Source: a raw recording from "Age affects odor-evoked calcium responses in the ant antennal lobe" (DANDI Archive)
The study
The authors image odour-evoked calcium in the antennal lobe of living clonal raider ants (Ooceraea biroi) and ask whether odour coding differs between young, nurse-like ants (about two weeks old) and older, forager-like ants (about two months old).

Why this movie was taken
It is one of many recordings pairing ants of each age with five general odorants, two alarm pheromones or paraffin oil solvent, at 3% or 48%. Here a 20-day-old worker (clonal line B; ie1-DsRed, ObirOrco-QF2, 15xQUAS-GCaMP6s) gets 48% 3-hexanone, a general odorant, triggered from 2.4 to 7.4 s. GCaMP6s reports calcium in Orco-positive olfactory sensory axons in glomeruli. Right antennal lobe by two-photon; up is lateral, right is anterior, though the picture may be rotated or mirrored. Top row: mean of 4 planes 25-70 µm deep; bottom row: 85-130 µm. Left: fluorescence, contrast set separately per row. Right: dF/F against the first 3 volumes (dark grey none, brighter a rise, black a fall). 40 volumes, 1.21 s apart, 0-47.18 s; 0.385 µm per pixel. Only 8 of 33 planes are used, so some glomeruli are missed. Planes are aligned in x and y only; depth shifts can cause flicker or mottling, and bleaching slow dimming.

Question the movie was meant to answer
Does calcium in the antennal lobe change around the odour stimulus, and if so where, when and for how long?

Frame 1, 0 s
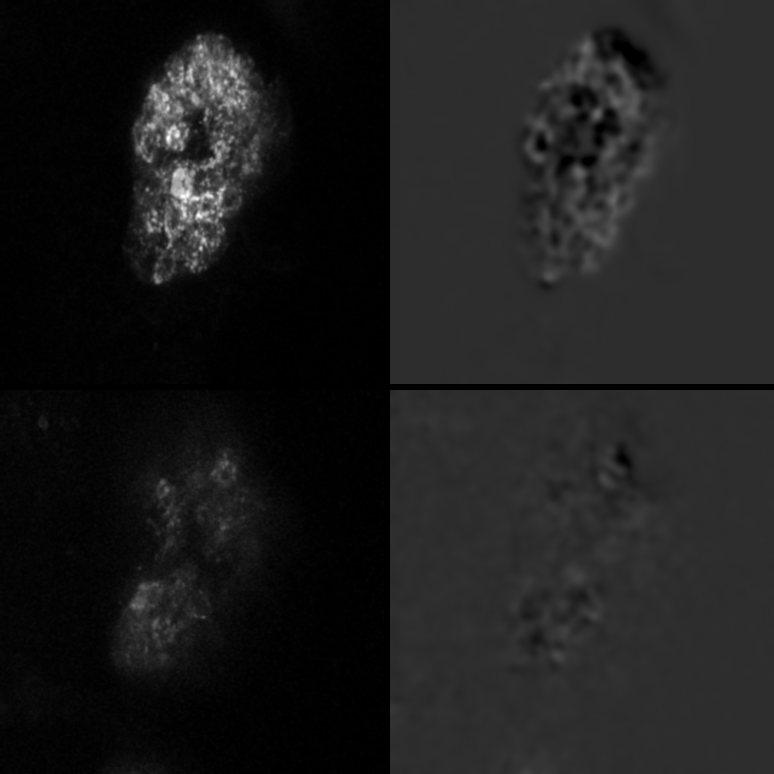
The antennal lobe is at rest before the odour, its sensory axons holding only baseline calcium. Each Orco-positive olfactory neuron has its cell body in the antenna and sends its axon here. In insects generally, neurons sharing a receptor converge on one glomerulus, where they excite projection neurons and local interneurons. Clonal raider ants have roughly 500 glomeruli, so an odorant's identity could be carried by which few of them are active. When an odorant opens receptor-Orco channels in the antenna, spikes travel to the axon terminals and calcium enters through voltage-gated channels, brightening GCaMP6s. The signal is therefore sensory input to the lobe, not its output. The experiment asks which glomeruli 48% 3-hexanone recruits, and for how long.

In the superficial planes, labelled terminals pack into an elongated neuropil around a dark core, probably unlabelled neurites or tissue lacking Orco axons. Two compact, brighter glomeruli beside the core may have denser axons, more GCaMP6s or higher resting calcium; one frame cannot tell. Deeper terminals form a larger cluster and sparser patches. The dF/F mottling, with dark spots around the core and along one edge, lies within the baseline volumes and fits slight tissue movement better than coordinated glomerular activity.

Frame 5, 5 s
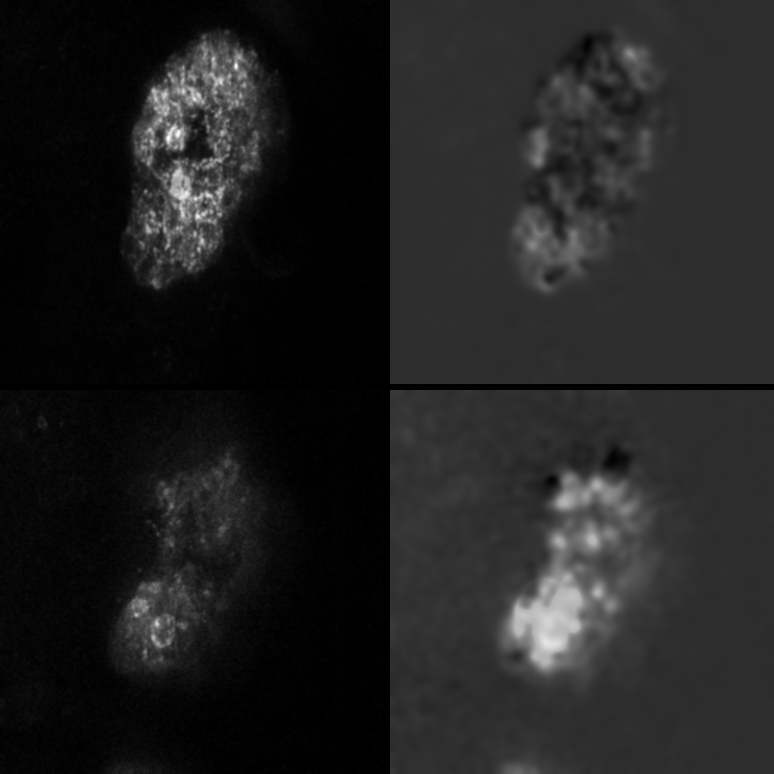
Between 3.6 and 4.8 s the deep part of the lobe brightens abruptly, most likely because 3-hexanone has reached the antenna and its neurons are driving calcium into their terminals. Mean deep fluorescence is still within about 5% of rest at 3.6 s and reaches about 1.6 times rest by 4.8 s, one to two volumes after the 2.4 s trigger; odour delivery and the indicator's slow rise probably explain the lag. The deep cluster rises most, with smaller foci toward the probable lateral end. Superficial terminals rise weakly, mainly over the deep cluster.

A ring-shaped glomerulus in the deep cluster, faint but already visible at rest, more than doubles its fluorescence in place, so it is not simply sliding into view. The same ant given 3-hexanone in another trial brightens in the same deep regions in the same volume, whereas its 48% ethanol trial shows no deep rise then. That favours odour-driven calcium. Some movement is still likely, because the lateral axon pattern changes and dark spots appear beside the brightening.

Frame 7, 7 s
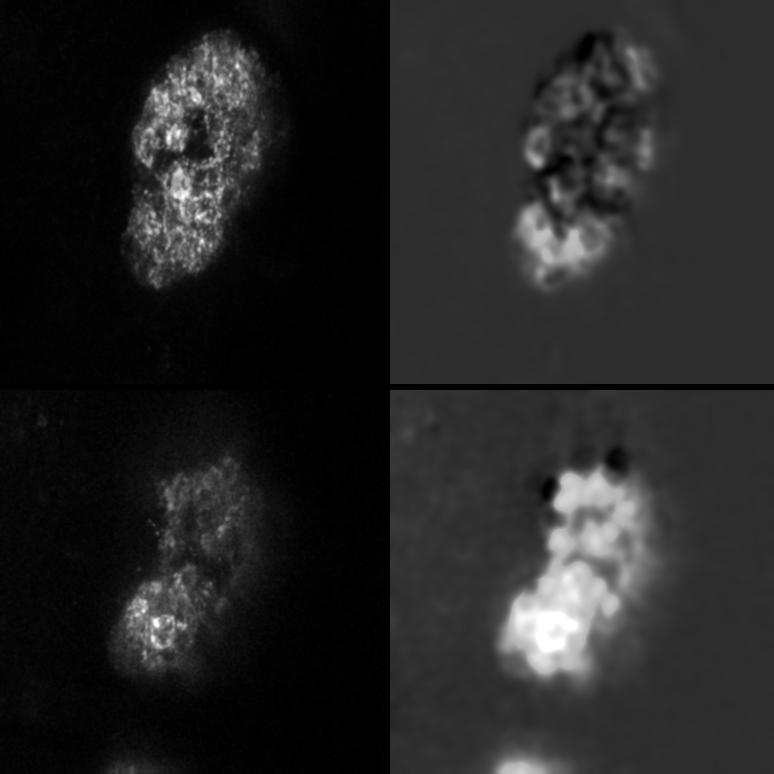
While the odour is still on, the deep part of the lobe keeps brightening, fitting sustained 3-hexanone drive that holds calcium entry into the sensory terminals above clearance. Deep fluorescence climbs from about 1.6 to 2.3 times rest between 4.8 and 7.3 s without a plateau. The ring-shaped glomerulus reaches nearly four times rest with its outline in place. The lateral foci grow and partly merge, so more terminals are probably being recruited, though light from neighbouring depths could blur them together. In honeybees, raising the concentration adds glomeruli to the response (PMC3474990), so a broad pattern is not surprising for an odour this strong.

A separate patch beyond the probable medial end, which began rising by 4.8 s, is now about three times rest. It may be the opposite lobe receiving the same odour through the other antenna.

Superficial terminals rise mainly over the deep cluster, with small rim foci elsewhere. Dark bands deepen between superficial glomeruli, and two deep lateral spots stay dark; displaced tissue or suppressed terminals could explain these decreases.

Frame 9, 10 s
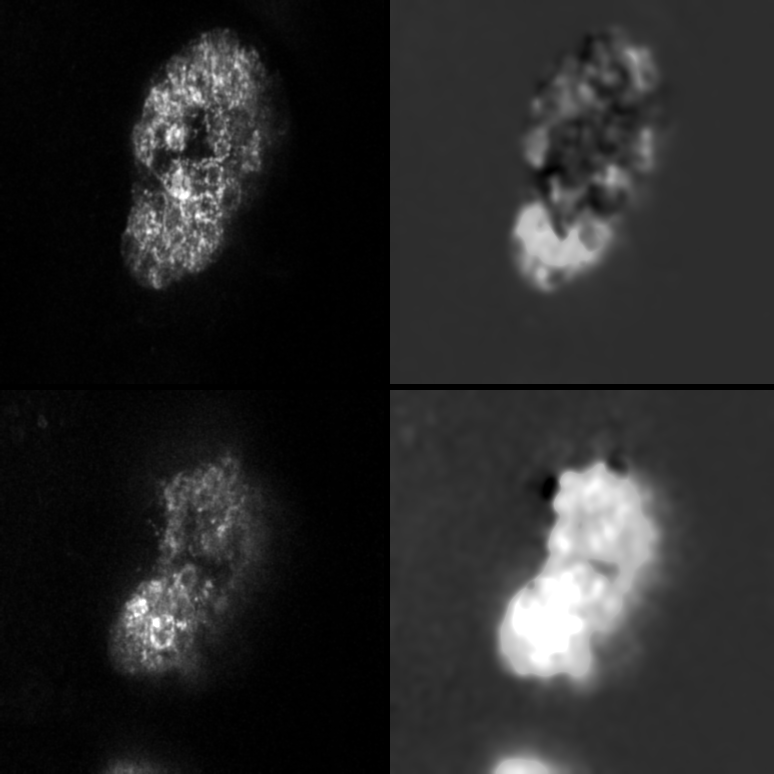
The deep part of the lobe keeps brightening after the odour command ends at 7.4 s, so calcium has not begun to fall. Deep fluorescence reaches about 3.3 times rest at 9.7 s. Sensory terminals could still be driven, because the onset also lagged the trigger, concentrated 3-hexanone may linger and GCaMP6s decays slowly. The rise now fills the deep cluster to its margins, and the lateral foci fuse into a continuous sheet, so input is probably broad, although scattered light must add to the fusion.

The deep ring keeps its size and place at nearly five times rest. A second compact glomerulus near it, bright since before the odour, has climbed steadily to more than three times rest, so it has been responding since onset. A second ring beside the first is also brightening, from a dimmer start. Superficial terminals over the deep cluster rise more evenly to about twice rest, while the lateral part of the superficial lobe gains only about 10% and mixes rises with falls. The superficial fine structure has also changed since rest, so some depth movement probably accompanies the response.

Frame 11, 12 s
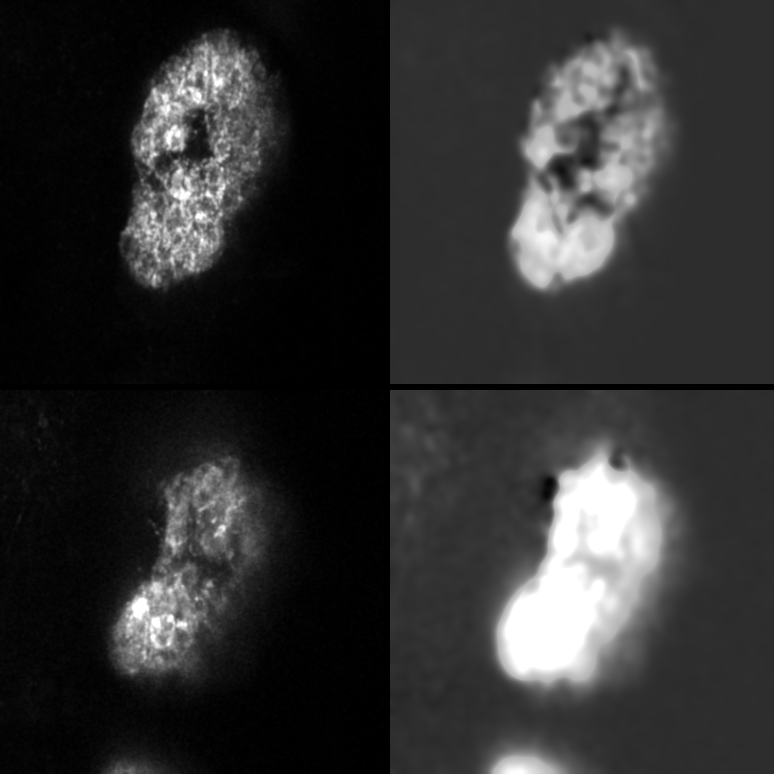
The lobe's fluorescence rise becomes nearly lobe-wide almost 5 s after the odour command ended, as more superficial terminals join the deep ones. Mean superficial fluorescence, which had been creeping up, steps from about 1.3 to 1.7 times rest between 10.9 and 12.1 s, while the deep planes go from about 3.9 to 4.7 times. A bright superficial glomerulus beside the core, almost flat through the odour, is among those that rise. Lingering odour could be recruiting less sensitive neurons, or a second burst of firing could have occurred.

A small depth shift could add to a step this fast, because the patch that may be the opposite lobe does not step with it and the superficial ring outlines lose clarity. Movement alone fits poorly, since both depth groups gain light together and neighbouring volumes remain well matched. Faint light just outside the deep lobe rises with it, probably scattered from the bright terminals.

The compact deep glomerulus and its neighbouring ring rise with the rest of the cluster, so neither is a late responder. No terminals show a clear post-odour decline yet.

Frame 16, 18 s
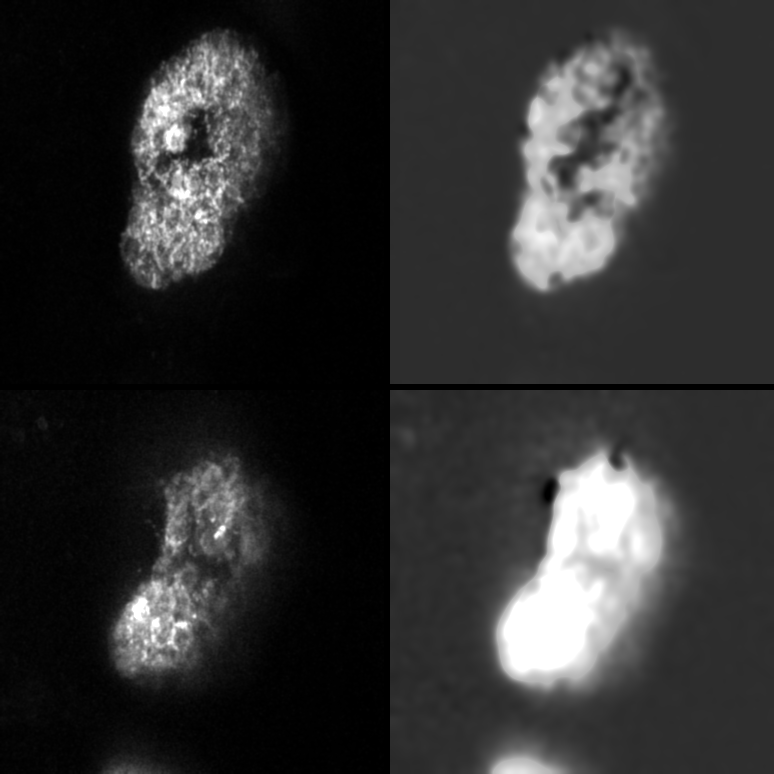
The lobe's calcium signal peaks and begins to decline. Deep fluorescence tops out at about 5.1 times rest at 13.3 to 14.5 s and superficial fluorescence at nearly 1.9 times, then both ease to about 4.8 and 1.7 times by 18 s, almost 11 s after the odour command ended. GCaMP6s alone should fall faster than this, so the terminals are probably still receiving input or clearing calcium slowly. In fly sensory axons, some responses also outlast the odour (PMC5960692). The deep dF/F is saturated and hides this early fall.

The same slow course follows 3-hexanone in this ant's other trial, so sustained calcium explains it more simply than tissue settling at a new depth. Movement still contributes: superficial fine structure no longer matches rest well, and a band of weak change or decrease runs through the core.

The deep ring stays in place while the second ring beside it, sharing part of its wall, becomes conspicuous and rises to about eight times its dim resting level. The compact glomerulus holds near its peak. Neighbouring glomeruli therefore differ in size and timing of response, although spillover of light keeps the values approximate.

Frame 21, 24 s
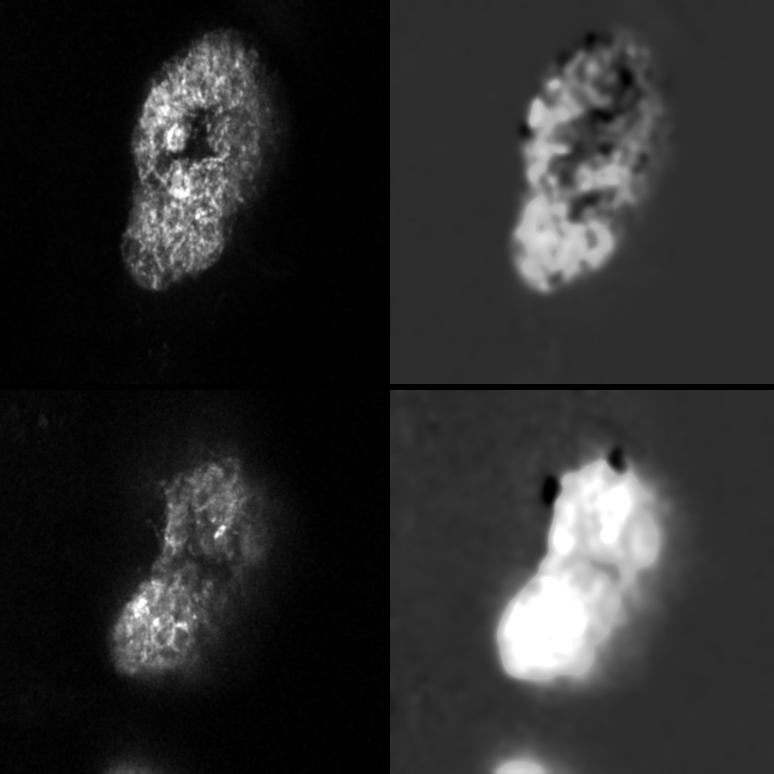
The lobe continues the slow decline that began after the 13 to 14 s peak. From 18 to 24 s deep fluorescence falls from about 4.8 to 3.7 times rest and superficial fluorescence from about 1.7 to 1.5 times. Superficial terminals dim most clearly at the lateral end, where small decreases multiply. Deep lateral terminals and the cluster's margins drop below display saturation, while the cluster's centre stays strongly elevated.

Falling calcium is the likeliest main cause: the superficial core, its bright glomeruli and the two deep rings keep nearly the same outlines, and terminals clear calcium as firing wanes. Bleaching is too slow to account for it, because in this ant's ethanol trial the deep planes lost only about 6% over the same period. Many glomeruli decline together, as expected if lingering 3-hexanone is leaving the antenna or if all terminals share a slow clearance.

The deep lateral dark spots persist and one darkens, so those areas are not simply returning to rest; displaced tissue or lasting suppression could keep them low. No glomerulus yet returns to baseline on its own.

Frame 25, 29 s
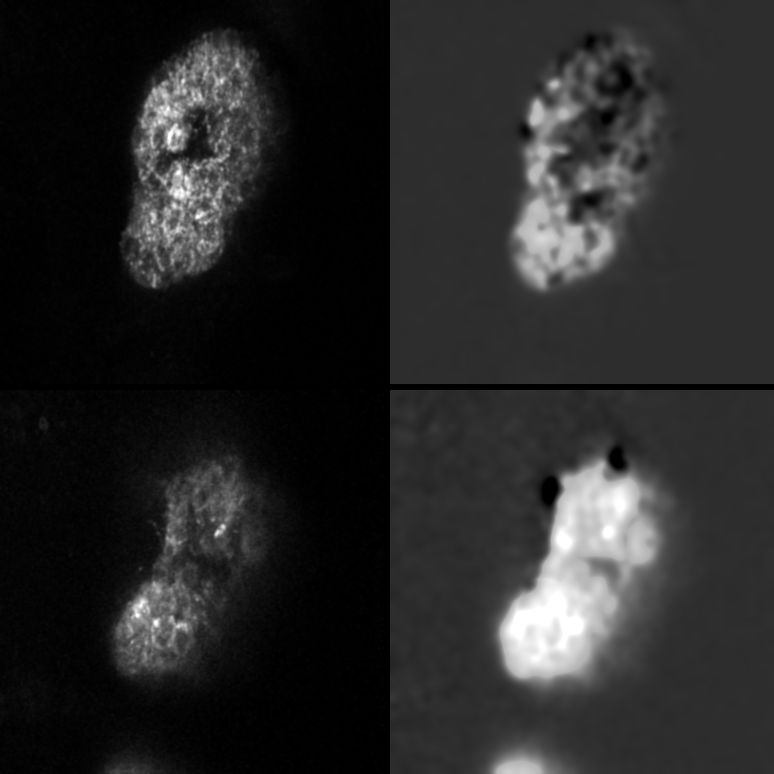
The lobe keeps losing calcium signal gradually, about 17 to 22 s after the odour command ended, yet the deep terminals stay near three times their starting level. By 29 s the deep excess has fallen to about half its peak. The deep cluster's saturated centre breaks into bright, glomerulus-sized patches separated by weaker ones, so unequal responses that saturation had hidden are becoming visible; unequal starting brightness also shapes the pattern. In the deep lateral part, two compact foci stand out as their surroundings fall. One is a small bright spot that rose with the odour and now falls nearly in parallel with its surroundings, so it needs neither a late response nor axons drifting into the planes.

Superficial terminals also dim, and a ring-shaped decrease becomes clearer near the lateral end. The superficial core and its bright glomeruli hold their outlines, so movement is now small. Deep fluorescence has lost more than 40% since its peak, against about 11% over the same time in this ant's ethanol trial, so the decline is mainly waning or slowly clearing calcium, with bleaching a lesser part. The deep dark spots persist, and the lateral-most grows, which may be local displacement or suppression.

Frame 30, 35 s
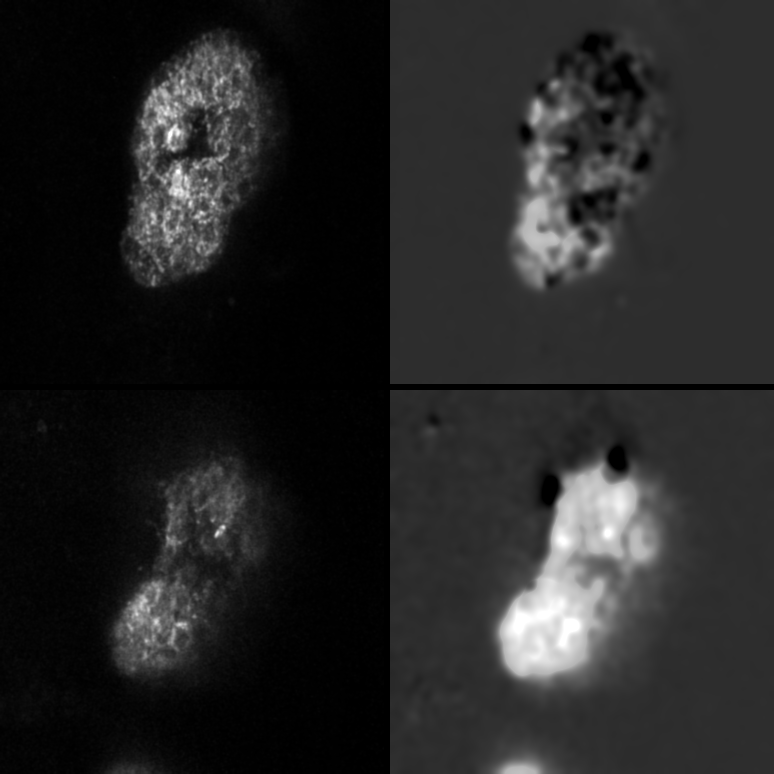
The lobe keeps dimming, and more superficial terminals now fall below their pre-odour fluorescence. At the lateral end, the ring-shaped decrease spreads into its neighbours, and decreases beside the core merge into a patch near the deep cluster. Clearing odour-driven calcium should return terminals to rest, not below it. Bleaching or displaced axons therefore explain these areas better, although inhibition of spontaneously active terminals could also lower their calcium. This ant's ethanol trial loses a similar 15% of superficial fluorescence by this time, so much of the mild loss needs no odour-specific cause.

The deep cluster loses more of its saturated centre, and its anterior margin breaks into weaker patches, but the deep planes are still about 2.5 times rest almost 28 s after the odour command ended. The fall continues at the same slow rate, with the calcium excess shrinking by about two thirds in 20 s, and follows the smooth course seen after 3-hexanone in this ant's other trial. The first deep ring is fading into the surrounding terminals, while the wall it shares with its neighbour stays bright. The decline remains gradual and shared, with no separate glomerular recovery.

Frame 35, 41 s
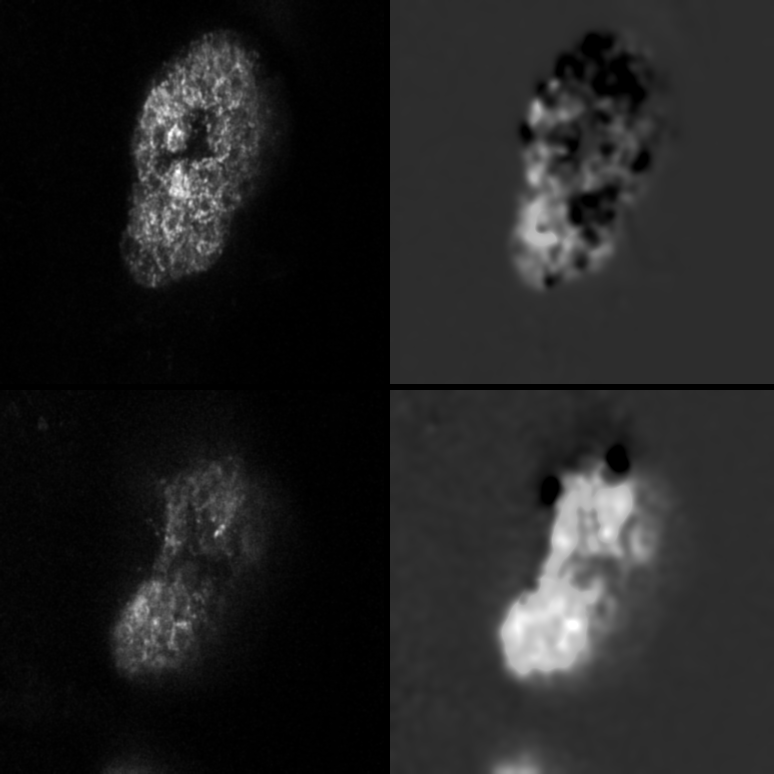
The lobe keeps losing calcium signal slowly, and by 41 s, almost 34 s after the odour command ended, the deep sensory terminals are still about twice their resting fluorescence. The excess continues to fall with a time constant near 19 s, far slower than the indicator itself, so terminals are probably still weakly driven by lingering 3-hexanone or clearing a large calcium load slowly. Bleaching adds a smaller loss.

In the superficial planes, where the mean is now within about 10% of rest, the existing decreases at the lateral end and beside the core deepen and join, while terminals over the deep cluster keep a weaker rise. Bleaching and displaced axons remain the likeliest causes of values below rest.

In the deep lateral part, a less elevated strip opens between two stronger bands, so the decline leaves an uneven pattern. Almost all the deep cluster drops below display saturation; its strongest area, around the two rings, shrinks to a small spot between 40 and 41 s, but both rings lose only about 10% or less then. This is part of the gradual fall rather than a sudden shift. The patch beyond the medial end dims in parallel, as expected if the opposite lobe shares the odour's slow decline.

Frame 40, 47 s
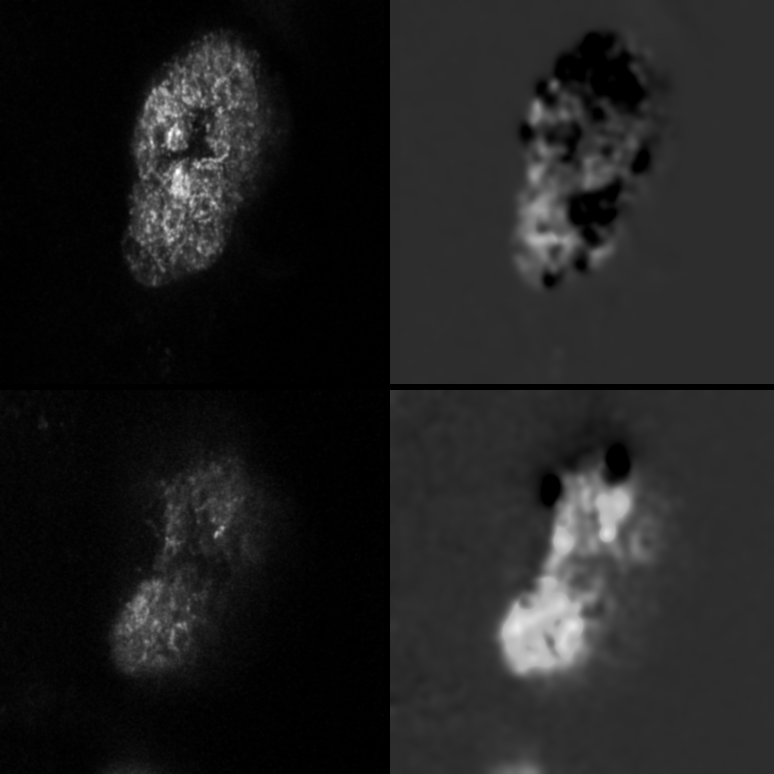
The recording ends with the lobe still losing calcium signal slowly and the deep sensory terminals at about 1.7 times rest, almost 40 s after the odour command ended. In the deep cluster, a narrow, less elevated cleft appears at about 42 s and lengthens by 47 s, while a notch forms at its lateral margin by 45 s. Such fine gaps look more like glomerular borders or slightly displaced axons than terminals switching off. The wall shared by the two deep rings is still the sharpest outline there.

Superficial decreases at the lateral end and beside the core become nearly solid, although mean superficial fluorescence is only back to rest. The superficial fine structure has not returned to its starting pattern as it does in this ant's other 3-hexanone trial, so displacement adds to bleaching here.

The deep rise is most simply a broad 3-hexanone response: it starts within about 2.4 s of the trigger, includes the probable opposite lobe and recurs in this ant's other trial but not with ethanol. Its slow tail outlasts the recording. The late superficial step and the local decreases are less secure, and a paraffin oil trial and depth-corrected data would help to assign individual glomeruli.

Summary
The antennal lobe receives Orco-positive axons from the antenna. GCaMP6s brightens when spikes let calcium into their terminals, so it reports sensory input. At 0 s the lobe was at rest, with dF/F mottling that suggests slight movement. After the 2.4 s trigger, the deep planes were near rest at 3.6 s, about 1.6 times rest at 4.8 s and still rising after the command ended at 7.4 s. Superficial terminals followed over the deep cluster, then stepped up more widely between 10.9 and 12.1 s. The signal peaked at 13 to 14 s, at about 5 times rest deep and 1.9 times superficially, and then fell slowly. By 47 s the superficial mean was back at rest, with some areas below it, and the deep planes were about 1.7 times rest. A deep ring-shaped glomerulus visible at rest brightened in place, which fits calcium better than new tissue sliding in. The same ant repeated the deep rise in another 3-hexanone trial, two other young ants showed it too, and this ant's ethanol trial did not. Some depth movement and bleaching remain.

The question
Yes. Calcium very probably rises in the sensory terminals after 48% 3-hexanone, starting 1.2 to 2.4 s after the trigger. It rises first and most in the deep cluster and deep lateral part, with weaker superficial input, mainly over that cluster until about 11 s. The peak comes about 6 s after the command ends, and the deep excess halves by about 29 s (time constant near 19 s), so the response outlasts the 47 s recording. The response is broad, and scattered light and display saturation prevent a count of responding glomeruli. The late superficial step, the deep lateral dark spots and the superficial decreases could include movement. There was no solvent trial to compare, but an older ant given 3% propionic acid also showed no rise.

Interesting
1. Two adjacent deep glomeruli show labelled axons concentrated in rings, and the second brightens more slowly than the first. Sensory terminals may occupy the rim and leave the centre to other neurites, as described in honeybees. I am moderately confident of the rings, less of their meaning. High-resolution stacks with filled projection neurons and a synaptic stain would test it.

2. The response keeps growing after the odour command and decays over tens of seconds. The same slow course, with time constants of 17 to 20 s, appears in this ant's other trial and in two other ants, so it is unlikely to be chance drift. In flies, sensory-axon responses to most odours return to baseline within 20 s, though some outlast the odour (PMC5960692). Concentrated 3-hexanone may linger on the antenna, or terminals may clear calcium slowly. My confidence in the slow tail is high, in its cause low. Measuring odour at the antenna while recording antennal spikes would separate these.

3. The deep patch beyond the probable medial end rises from 4.8 s, peaks near 5 times rest and falls in parallel with this lobe. It does so in the other 3-hexanone trials but not with ethanol. It is probably the opposite lobe receiving input from its own antenna. My confidence is moderate. Imaging both lobes while stimulating or removing one antenna would test it.

